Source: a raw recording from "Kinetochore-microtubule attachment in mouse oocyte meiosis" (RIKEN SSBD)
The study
The authors image live mouse oocytes in meiosis I and ask how the stability of kinetochore-microtubule attachments is regulated over time and in space, including the role of Aurora B and C kinases.

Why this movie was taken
It belongs to a collection following kinetochores and chromosomes in oocytes, with the Aurora B/C inhibitor AZD1152 said to be added 3 h after nuclear envelope breakdown. The frame of addition is not recorded, this oocyte may be an untreated control, and the stage at the first frame is not given. Left: confocal maximum projection of 17 planes 1.5 µm apart; green is mEGFP-CENP-C (kinetochores), magenta is H2B-mCherry (chromosomes). Right: transmitted light, middle plane only. Frames are about 5.07 min apart, 43 in all, 0 to 212.7 min; 2 are missing and black. Field 30 µm, 0.119 µm per pixel. Depth is lost in the projection, microtubules are not labelled, bleaching is uncorrected, contrast is fixed for this movie, and jumps of the whole field are probably microscope re-centring.

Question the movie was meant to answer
How do the positions and arrangement of kinetochores and chromosomes change over the recording, and is any change attributable to Aurora B/C inhibition visible?

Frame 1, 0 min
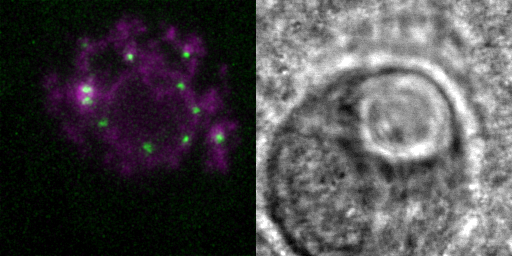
This is a mouse oocyte at the threshold of meiosis I, with its 20 bivalents (paired homologous chromosomes) still spread through the nucleus, or germinal vesicle. H2B-mCherry marks chromatin, and mEGFP-CENP-C marks the inner kinetochore, where microtubules will later attach. After nuclear envelope breakdown, oocytes build a spindle without centrosomes, and kinetochores must capture microtubules so that homologs are pulled toward opposite poles. In other work, Aurora B and C phosphorylate kinetochore proteins and destabilise attachments, allowing wrong ones to be corrected; AZD1152 would test how much this matters as attachments mature.

The nucleus is probably intact, because it still holds a large round nucleolus, roughly 10 µm across, and chromatin dispersed over about 24 by 19 µm. The envelope itself is not clear: the conspicuous smooth curve in transmitted light cannot be it, since chromatin extends up to 5 µm beyond it, and is probably an oil droplet left by injection that overlaps the nucleus. Chromatin is diffuse and strand-like, wrapping the nucleolus, which excludes H2B, and individual bivalents cannot be told apart. About eleven CENP-C foci are visible, many along the nucleolar rim, and one pair sits in a dense chromatin clump. Because 20 bivalents carry 40 kinetochores, most foci probably hold several centromeres clustered together, although projection overlap also lowers the count. Spindle attachment has probably not begun, and if AZD1152 comes 3 h after breakdown as described, this is a pre-drug state.

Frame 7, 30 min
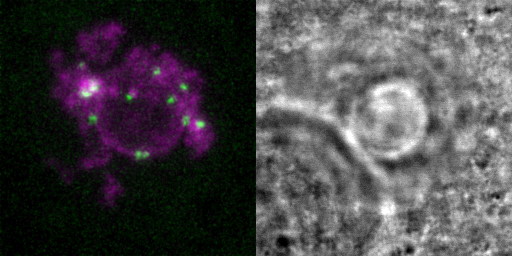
Chromatin is condensing inside what is probably still a closed nucleus, shortly before envelope breakdown. H2B-mCherry becomes about 40% brighter over the chromatin and its projected area falls by about a quarter, which suggests condensation because bleaching would dim it. The nucleolus persists as a sharp round body with CENP-C foci still at its rim, and the chromatin still fills much the same 20 µm territory, so the centromeres remain anchored around it. Individual bivalents still cannot be resolved. One rim cluster elongates into a close pair, so clusters may be starting to loosen.

The large smooth curve that framed the nucleolus through 15 min lies to one side of it by 30. Since this body is probably an injection droplet overlapping the nucleus, its shift reflects movement or refocusing, not an opening envelope. The nucleolus looks slightly smaller in the single transmitted plane (about 9 rather than 10 µm), which could be early disassembly or the same focus change.

Before or close to breakdown, AZD1152 at 3 h would be hours away, so these changes probably owe nothing to Aurora inhibition.

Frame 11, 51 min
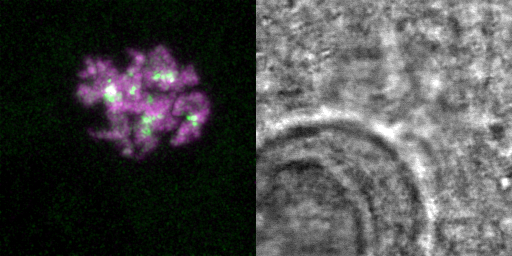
The nuclear envelope has probably just broken down, putting the oocyte in early prometaphase I: the nucleolus has dissolved and the chromatin is condensing and drawing together. Transmitted light still shows the nucleolus at 35 min, with a faint line arching over it that may be folding envelope; neither remains at 41, and the H2B-poor cavity closes by 46. Breakdown therefore probably fell near 35 to 40 min, though no envelope marker fixes it. This is probably driven by CDK1. Thin chromatin strands that trailed outward at 35 to 41 retract or fold in, reducing the chromatin from about 22 to 16 µm across as arms and loops sharpen. One kinetochore-bearing group separates, then is drawn back against the main mass, perhaps by early microtubules.

CENP-C foci on the nucleolar rim split into rows of smaller foci, so clustered centromeres are loosening even as nucleolar collapse brings them closer. No spindle axis is evident. Drug action is unlikely this early, because 3 h after such a breakdown would fall near 215 to 220 min.

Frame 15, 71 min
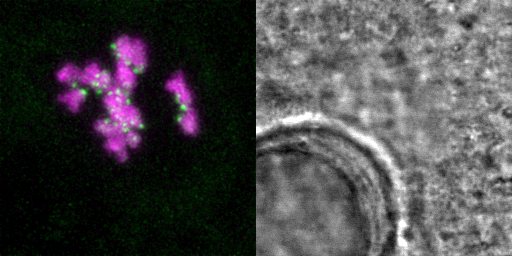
The oocyte is packing its chromatin into compact chromosomes and separating its clustered kinetochores. H2B-mCherry becomes brighter and the threads and loops seen at 51 min turn into smooth, thick lobes by 66, which fits continued condensin-driven compaction. The large CENP-C clusters break up mostly by 61 min, leaving many small, scattered foci, probably single or closely paired kinetochores. Bivalents in the main mass still overlap too much to count.

The outlying group, earlier drawn back, now leaves: a thin chromatin link remains at 61 min, is gone by 66, and a gap of about 4 µm lies between them at 71. Its three or four kinetochores, perhaps two bivalents, mostly face the main mass while its arms lie outward. In other work, early microtubule balls push chromosomes to their surface with kinetochores inward, so microtubules may be growing into this gap, though they are unlabelled. The main mass lengthens and narrows, but no ordered belt or plate exists. At about 35 min after presumed breakdown, none of this suggests AZD1152.

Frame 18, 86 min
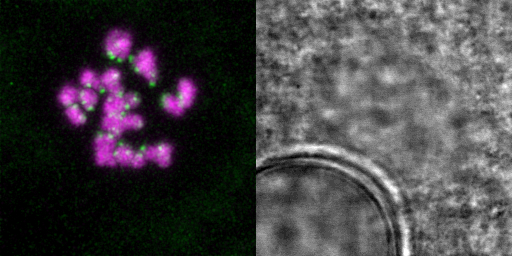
The bivalents are separating and spreading around a shared central space, probably on the surface of a growing ball of microtubules, before any spindle poles are evident. At 76 min the main mass is still joined, although bodies on its flank are beginning to separate. By 86 min two large bodies have left one end, four compact units stand apart on the flank, and the opposite end has spread sideways into a row. Most of this occurs within 10 minutes, so active pushing or capture by microtubules is more likely than drift.

CENP-C foci lie on the inner faces of the detached bodies and the row, with arms outward, which strengthens the microtubule-ball idea. The outlying pair folds into a compact bend but stays in this arc rather than drifting away. Transmitted light shows a smoother, roughly round zone here, perhaps where microtubules exclude organelles.

The central chromosomes still overlap, and projection cannot distinguish a shell from a ring. About 50 min after presumed breakdown, this resembles normal prometaphase, probably pre-drug.

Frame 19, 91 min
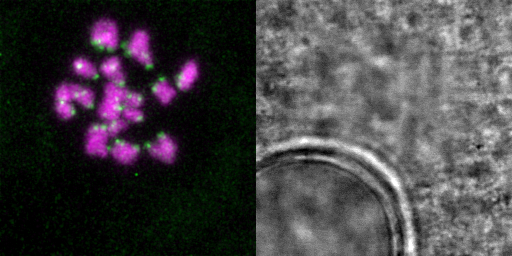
The bivalents are separating from their neighbours while staying around the shared central space. The arrangement still spans about 17 µm, so individual chromosomes are being pulled or pushed apart rather than the whole group expanding. The bent outlying pair splits into two bodies, supporting the earlier guess of two bivalents, and the row at the opposite end breaks into three. Microtubules sliding chromosomes along the surface of the ball would explain this, as would continued compaction loosening contacts between arms.

CENP-C foci still mostly face inward; the inner outlying body now shows two, about 1.4 µm apart, on its inward side. On the flank, one bivalent has detached, with foci near its two ends about 2.3 µm apart. It might be starting to be stretched between homologous kinetochores, but one frame cannot establish this. Two or more of its neighbours now overlap in a C-shaped group.

The central column remains unresolved, perhaps because chromosomes on the near and far surfaces overlap. No spindle axis or plate is evident.

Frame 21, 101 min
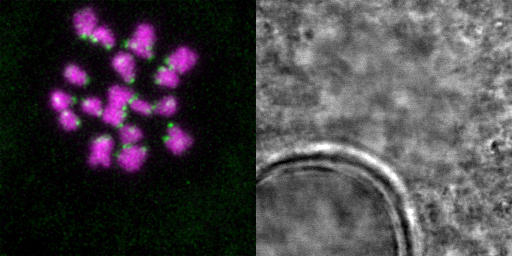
The bivalents have become largely individual, probably because microtubule forces are spacing them over the surface of the ball. By 96 min the C-shaped flank group resolves into three bodies, and material leaves the central column on two sides. By 101 the body beyond one end has split in two, and about 18 units can be distinguished, close to the expected 20 bivalents. The whole arrangement widens to about 19 µm along one direction, so some outward spread now accompanies the separation of neighbours.

Most CENP-C foci still point inward. One peripheral bivalent keeps two foci, about 1.6 µm apart, projecting from its inner side, so its kinetochores are probably engaged by microtubules but not pulled to opposite ends. The flank bivalent suspected of stretching now shows one clear inward focus, weakening that idea. Several bodies still lie centrally, which fits a shell better than an end-on ring. About 65 min after presumed breakdown, this is probably pre-drug.

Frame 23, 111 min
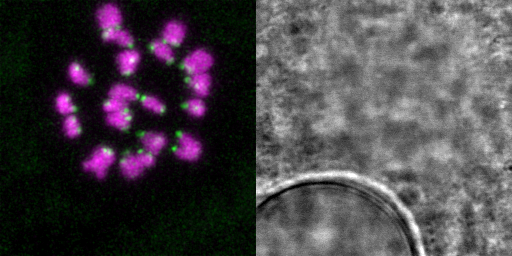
The bivalents are being cleared from much of the shared centre and spaced along its rim, which suggests the shell is reorganising toward a ring. Next to the right-hand rim, an inner bivalent slides outward to lie beside its neighbour, while another at the lower end leaves the central column. The span grows modestly, to about 20 µm. In other mouse oocytes, chromosomes congress along the surface of the spherical young spindle to the rim of its future equator, forming a "prometaphase belt" (PMC12457643), and this could be one seen nearly end-on. Three bodies still clump off-centre, however, including one that has moved in to join them, so the ring is incomplete and my earlier preference for a shell is weakened.

Rim kinetochores mostly still face inward. Two rod-shaped bivalents now show CENP-C foci at opposite ends, roughly 2.7 µm apart; one had a similar separation at 101 min and the other was partly hidden then. They may have homologs facing opposite ways, but without progressive lengthening this does not establish tension or bipolar attachment. About 19 bodies are distinguishable, and at about 75 min after presumed breakdown this is probably pre-drug.

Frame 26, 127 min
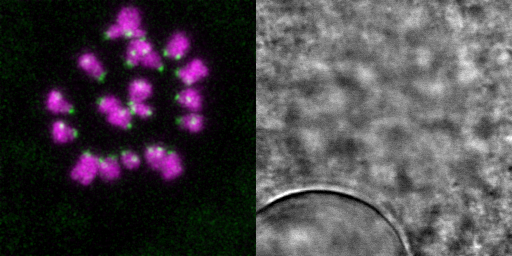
The microtubule ball is probably finishing the belt but is still moving bivalents about within it, so the system is sorting rather than aligned. At the lower rim, two bivalents that overlapped at 111 min separate by 116, and an inner one settles into line, giving a row of five with kinetochores facing inward. The right-hand bivalents loosen into an evenly spaced arc. The overall span stays near 20 µm, so this is redistribution along the surface, not expansion.

Clearing of the centre has stalled: the inner rod-shaped bivalent moves in to join the other three, which reshuffle around it, and the upper rod leaves its rim neighbour to overlap an inner one. The inner rod's CENP-C foci do not move apart (roughly 2.6 to 2.2 µm), and the other rod is now partly hidden, which weakens the case for stable bipolar tension. A left-rim bivalent does extend toward the centre, kinetochore first, consistent with pulling, though tilting could look the same. At about 90 min after presumed breakdown, nothing points to AZD1152.

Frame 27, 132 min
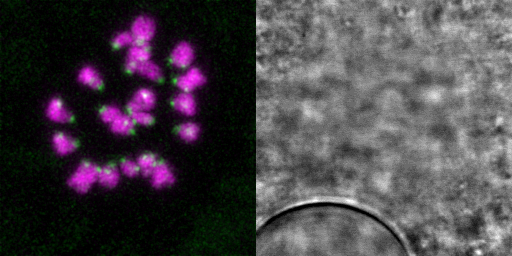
The belt stays in place while microtubules probably continue nudging individual bivalents around it. Once the shift shared by the whole field is discounted, the overall span remains near 20 µm and most bivalents barely move. The two at the right end of the lower row slide about 1 µm toward their smaller neighbour, closing a gap, and one on the right-hand rim presses up against the next. The large uppermost bivalent slides further, by about 1.5 µm, exposing a smaller kinetochore-tipped lobe beside it. Such selective movement suggests local forces rather than spindle-wide congression.

In the central group, which still does not clear, the round bivalent now tapers toward a CENP-C focus, and the small lower-row bivalent shows foci nearer its opposite ends (roughly 1.4 to 1.9 µm apart). Kinetochore pulling could cause both, but tilting is as likely over one frame. Rim kinetochores still face inward, so stable biorientation is not evident. At about 95 min after presumed breakdown, AZD1152 remains unlikely.

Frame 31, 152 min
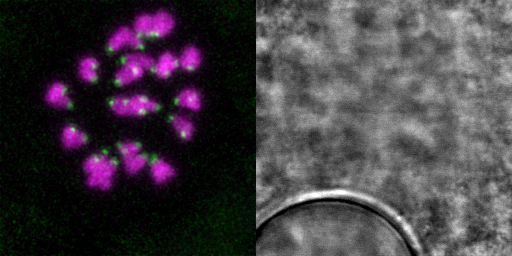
Several inner bivalents now seem to be under opposing kinetochore forces, while microtubules keep redistributing the rest. The upper rod becomes fully visible at 137 min, with CENP-C foci at its two ends about 4 µm apart, and stays near 3.7 to 4.2 µm through 152, well above the roughly 2.7 µm at 111 min. That persistence revives the case for bipolar tension, although overlapping neighbours make the later foci harder to assign. In other mouse oocytes, bivalents in the inner spindle also stretch before those at its rim (PMC12457643).

The round tapered bivalent leaves the central group within 5 minutes, moving about 2 µm kinetochore-last to join the rod. The remaining three close into a bar by 142 and hold that shape. A right-rim bivalent moves about 3 µm inward, mostly after 142, and the lower row gathers into three clusters.

The span stays near 21 µm and many rim kinetochores still face inward, so biorientation is not general and no plate has formed. At about 115 min after presumed breakdown, this is probably still pre-drug.

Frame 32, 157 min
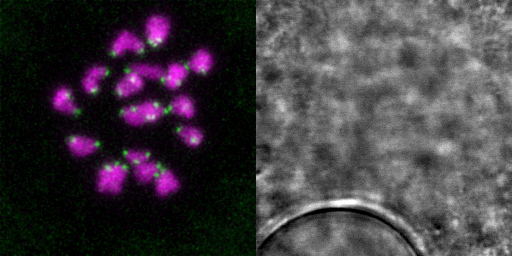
Kinetochore pulling seems to be spreading from the inner bivalents to the rim, as expected while the microtubule ball becomes bipolar. Two left-rim bivalents lengthen within 5 minutes. In the upper one, CENP-C foci separate from about 1.5 to 2.7 µm and the chromatin bends into an arc with a focus at each tip; in the lower one they go from about 1.7 to 2.9 µm, ending at opposite ends. Separation of kinetochores together with changed chromosome shape favours stretching, although tilting into view could contribute. The upper rod still spans about 4 µm, with clearer end foci, strengthening its case for tension.

The rod, lower-left bivalent and small lower-row bivalent now lie roughly parallel, perhaps along an emerging spindle axis, but others do not.

A right-rim bivalent moves about 1.5 µm inward, kinetochore first, almost meeting the central bar. The two uppermost bodies merge into one, probably by overlap. The span stays near 21 µm and no plate has formed. This is about 2 h after presumed breakdown, when control spindles in other mouse oocytes begin to elongate (PMC12457643), so it is probably pre-drug.

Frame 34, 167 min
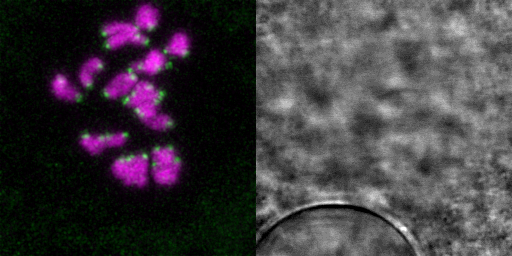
Bipolar forces are probably beginning to gather the belt toward a broad plate. The chromosomes' long span stays near 21 µm, but their width falls from about 19 to 16 µm, roughly along the direction in which several stretched bivalents point. Most narrowing comes from right-rim bivalents moving inward: the lowest travels about 2 µm by 162 min, its kinetochores separating from about 2.1 to 3.2 µm, then joins the central group.

The round tapered bivalent probably becomes a rod, its CENP-C foci moving steadily apart from 2.1 to 2.6 to 3.7 µm, the best evidence yet for stretching. The older rod probably slips behind a neighbour. The merged upper body resolves into two parallel bivalents with foci toward both ends, confirming overlap.

The small lower-row bivalent and lower-left one meet end to end, while kinetochores of the other lower-row bivalents mostly still face inward, so alignment is uneven. At about 130 min after presumed breakdown, this resembles normal congression, probably pre-drug.

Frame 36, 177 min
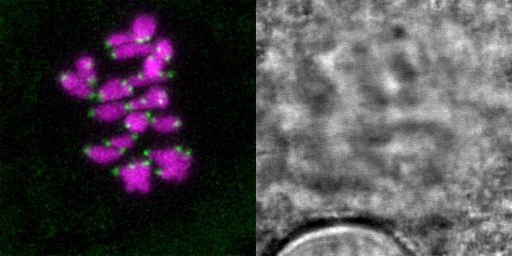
The belt's bivalents are probably biorienting along a shared spindle axis: most in the middle now lie roughly parallel, across the belt's long dimension, with CENP-C foci at opposite ends. By 172 min the right-rim bivalent that had joined the central group stands apart again, its kinetochores about 2.9 µm apart at both 172 and 177. By 177 the rest of that clump opens into distinct bodies, including a rod spanning about 4 µm. The two end-to-end bivalents slide alongside each other, keeping end foci near 3.3 and 4 µm, so tension is probably sustained.

The lowest left-rim bivalent curves with both foci inward at 172, then turns diagonally with foci at opposite ends (roughly 2.9 to 4 µm), perhaps as one kinetochore engages the other pole. The upper right outlier moves about 2 µm inward after 172.

The span stays near 21 µm, and the two lowest clusters keep most kinetochores inward, so alignment is incomplete. At about 140 min after presumed breakdown, this is probably pre-drug.

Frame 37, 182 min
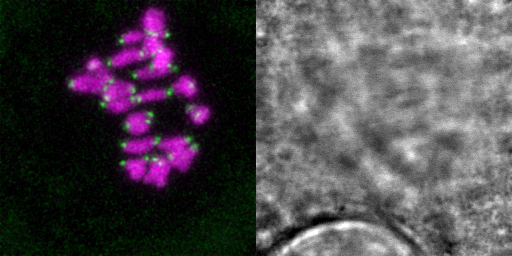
The bivalents are still testing their attachments: some align better while others leave the belt, so biorientation is reversible here. The right-rim bivalent with kinetochores about 2.9 µm apart at 172 and 177 moves roughly 3 µm outward, and its CENP-C foci now lie only about 1.2 µm apart. It may have lost one pole's attachment and been pulled toward the other, though tilting could also shorten the spacing. This weakens my claim that its tension was sustained. Its upper neighbour also moves over 2 µm outward, uncovering a rod with a focus at each end.

Meanwhile, the diagonal left-rim bivalent swings nearly parallel to the shared axis, and one or both of the lower-left pair slide inward. Below, one cluster opens into two bodies whose kinetochores still face inward.

In other mouse oocytes, Aurora B/C-dependent correction repeatedly releases attachments, which could explain this. At about 145 min after presumed breakdown, this is probably pre-drug.

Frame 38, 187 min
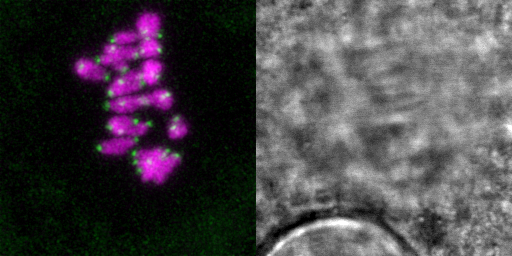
Bipolar forces are pulling the belt together again, so the outward excursions seen at 182 min were brief. With the shared field shift discounted, both right-rim bivalents return about 2 µm inward, and the left-rim group also closes up; one of its members probably merges into the upper row. The arrangement narrows from about 16.5 to 13 µm while its long span stays near 20 µm, as expected when a plate is being gathered along the spindle axis.

The lowest cluster compacts, and its CENP-C foci, previously mostly inward, now lie along both pole-facing sides, so its bivalents are probably biorienting too, although overlap hides the pairs. The lower-left rod keeps end foci about 4 to 4.5 µm apart, consistent with sustained tension. The detached right-rim bivalent, however, still has foci only about 1 µm apart: it has moved inward without visibly stretching, so it may still lack a stable link to one pole, or be tilted. At about 150 min after presumed breakdown, this is probably pre-drug congression.

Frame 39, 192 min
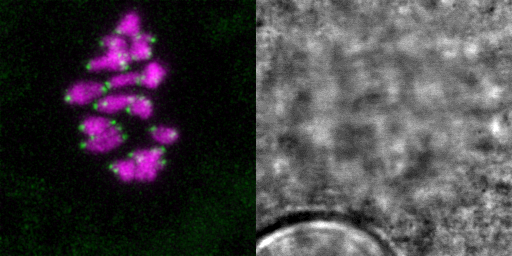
Bipolar forces now appear to stretch bivalents that had lagged, so attachments are recovering without the belt narrowing further. The detached right-rim bivalent, with CENP-C foci only about 1 µm apart at 182 and 187, now holds them near 2.5 µm at opposite ends, and its chromatin lengthens roughly along the shared axis. It hardly moves inward, so it has probably regained a link to the second pole without yet congressing, though turning out of a tilt could look the same.

The upper left outlier probably slides 2 to 3 µm down the belt and swings to lie nearer its neighbours' direction, its foci separating from about 3.2 to 4.4 µm. The two lower-left bivalents close up and overlap, keeping foci at both pole-facing sides. The lowest cluster loosens but keeps foci on both sides too.

The arrangement stays near 20 by 13 µm, still a ragged plate. At about 155 min after presumed breakdown, this recovery is probably pre-drug.

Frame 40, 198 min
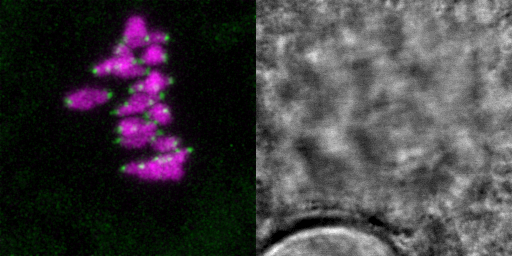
Bipolar forces are gathering most bivalents into a tighter plate, but one stays behind despite apparently being stretched. Discounting the shared field shift, the lower-left pair moves about 3 µm inward and the middle rods about 2 µm, one sliding to overlap its right-hand neighbour. Apart from the outlier, bivalent centres now occupy a band about 5 µm wide, down from roughly 7, while the long span stays near 20 µm.

The left outlier does not follow and drifts about 1 µm the other way, so it now lies several micrometres off the plate. Its CENP-C foci remain at opposite ends, about 4.5 to 5 µm apart, which suggests tension from both poles; stretching and congression are therefore separable here. Its pole-directed forces are perhaps unbalanced.

The right-rim bivalent keeps foci about 2.5 µm apart, supporting recovery. The lowest cluster becomes a wedge with foci at both tips but several along its upper edge, so its biorientation remains uncertain. At about 160 min after presumed breakdown, AZD1152 is probably still to come, and this resembles ordinary congression.

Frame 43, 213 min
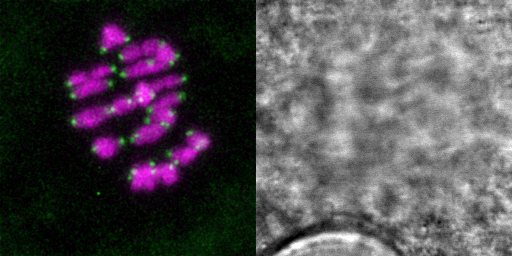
The bivalents lose their tight alignment while most stay stretched along the shared spindle axis, so biorientation persists without stable congression. By 203 min the upper-left bivalents slide poleward to join the former outlier; by 213 the narrow band has opened into two staggered tiers, about 14 µm across its middle, with the long span still near 20 µm. The tighter plate at 198 was therefore transient.

This is not anaphase: bivalents in both tiers keep CENP-C foci at opposite ends, about 4.5 to 5.5 µm apart in the left-hand rods, so homologs remain joined. Unbalanced pole-directed forces probably shift whole bivalents. The lowest cluster breaks up after 208, two members swinging outward with most foci facing inward, so biorientation there remains doubtful.

At about 175 min after presumed breakdown, the stated 3 h has probably not quite passed, and a similar excursion occurred at 182. Nothing here can be attributed to Aurora B/C inhibition; the drug may well have been added only after this recording ended.

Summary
In mouse meiosis I, microtubules must link the kinetochores of paired homologs to opposite spindle poles. This oocyte began with a large nucleolus, dispersed chromatin and about eleven CENP-C foci, many along the nucleolar rim, probably in an intact nucleus. Chromatin condensed until the nucleolus vanished between 35 and 41 min, which probably marks envelope breakdown. Chromatin then drew together and compacted while centromere clusters split into smaller foci (46 to 71 min). From 76 to 101 min the bivalents separated around a shared space, kinetochores mostly inward, probably on a growing microtubule ball. They formed an incomplete belt by 111 to 132 min. From about 137 min some inner bivalents lengthened with CENP-C foci at opposite ends, followed by rim ones from 157, and by 177 many lay parallel, so bipolar tension probably spread through the belt. Alignment stayed dynamic: bivalents left the belt at 182, gathered tightly at 198, and opened into two staggered tiers by 213. Homologs remained joined, with no anaphase.

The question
The movie answers the first part clearly and the drug part not at all. Kinetochores changed from clustered foci around the nucleolus (0 min), to inward-facing foci on separating bivalents (91), to a belt (132), and then mostly to opposite ends of parallel, stretched bivalents (182, 213). Microtubules and attachments were not imaged, so biorientation is inferred from spacing and shape, and projection makes tilt a competing explanation. The course fits untreated oocytes, in which bivalents form a belt and spindles begin to elongate about 2 h after breakdown (PMC12457643).

No change can be assigned to Aurora B/C inhibition. Three hours after presumed breakdown falls near 215 to 220 min, probably just past the last frame, and treatment is unconfirmed. The loosening from 198 to 213 min resembles the earlier excursion at 182. Any drug effect would more probably lie in a second recording; that of another oocyte in the session opens with some bivalents stretched to nearly 7 µm and others unaligned, but its drug state is not recorded.

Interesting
1. Stretching and congression separate. At 198 min one bivalent lay off the plate with foci about 4.5 to 5 µm apart, and stretched rods occupied two tiers at 213. Bipolar tension may precede balanced positioning forces. Moderately sure; test with labelled microtubules and poles, 3D kinetochore tracking and perturbed polar ejection forces.

2. One right-rim bivalent's CENP-C spacing fell from about 2.9 to 1.2 µm between 177 and 182 min, then recovered to 2.5 by 192. This could be release and recapture by one pole. Low to moderate confidence, because tilt could mimic it; test with faster 3D imaging in control and confirmed AZD1152-treated oocytes.

3. The lowest bivalents kept inward kinetochores longest. They lie at the belt's outer end, and in other mouse oocytes outer bivalents stretch later than inner ones (PMC12457643), so position alone may explain it. They also lay nearest the large smooth body, probably an injection droplet, which might crowd the spindle locally. Low confidence; test by comparing oocytes with and without such a body, or displacing it.

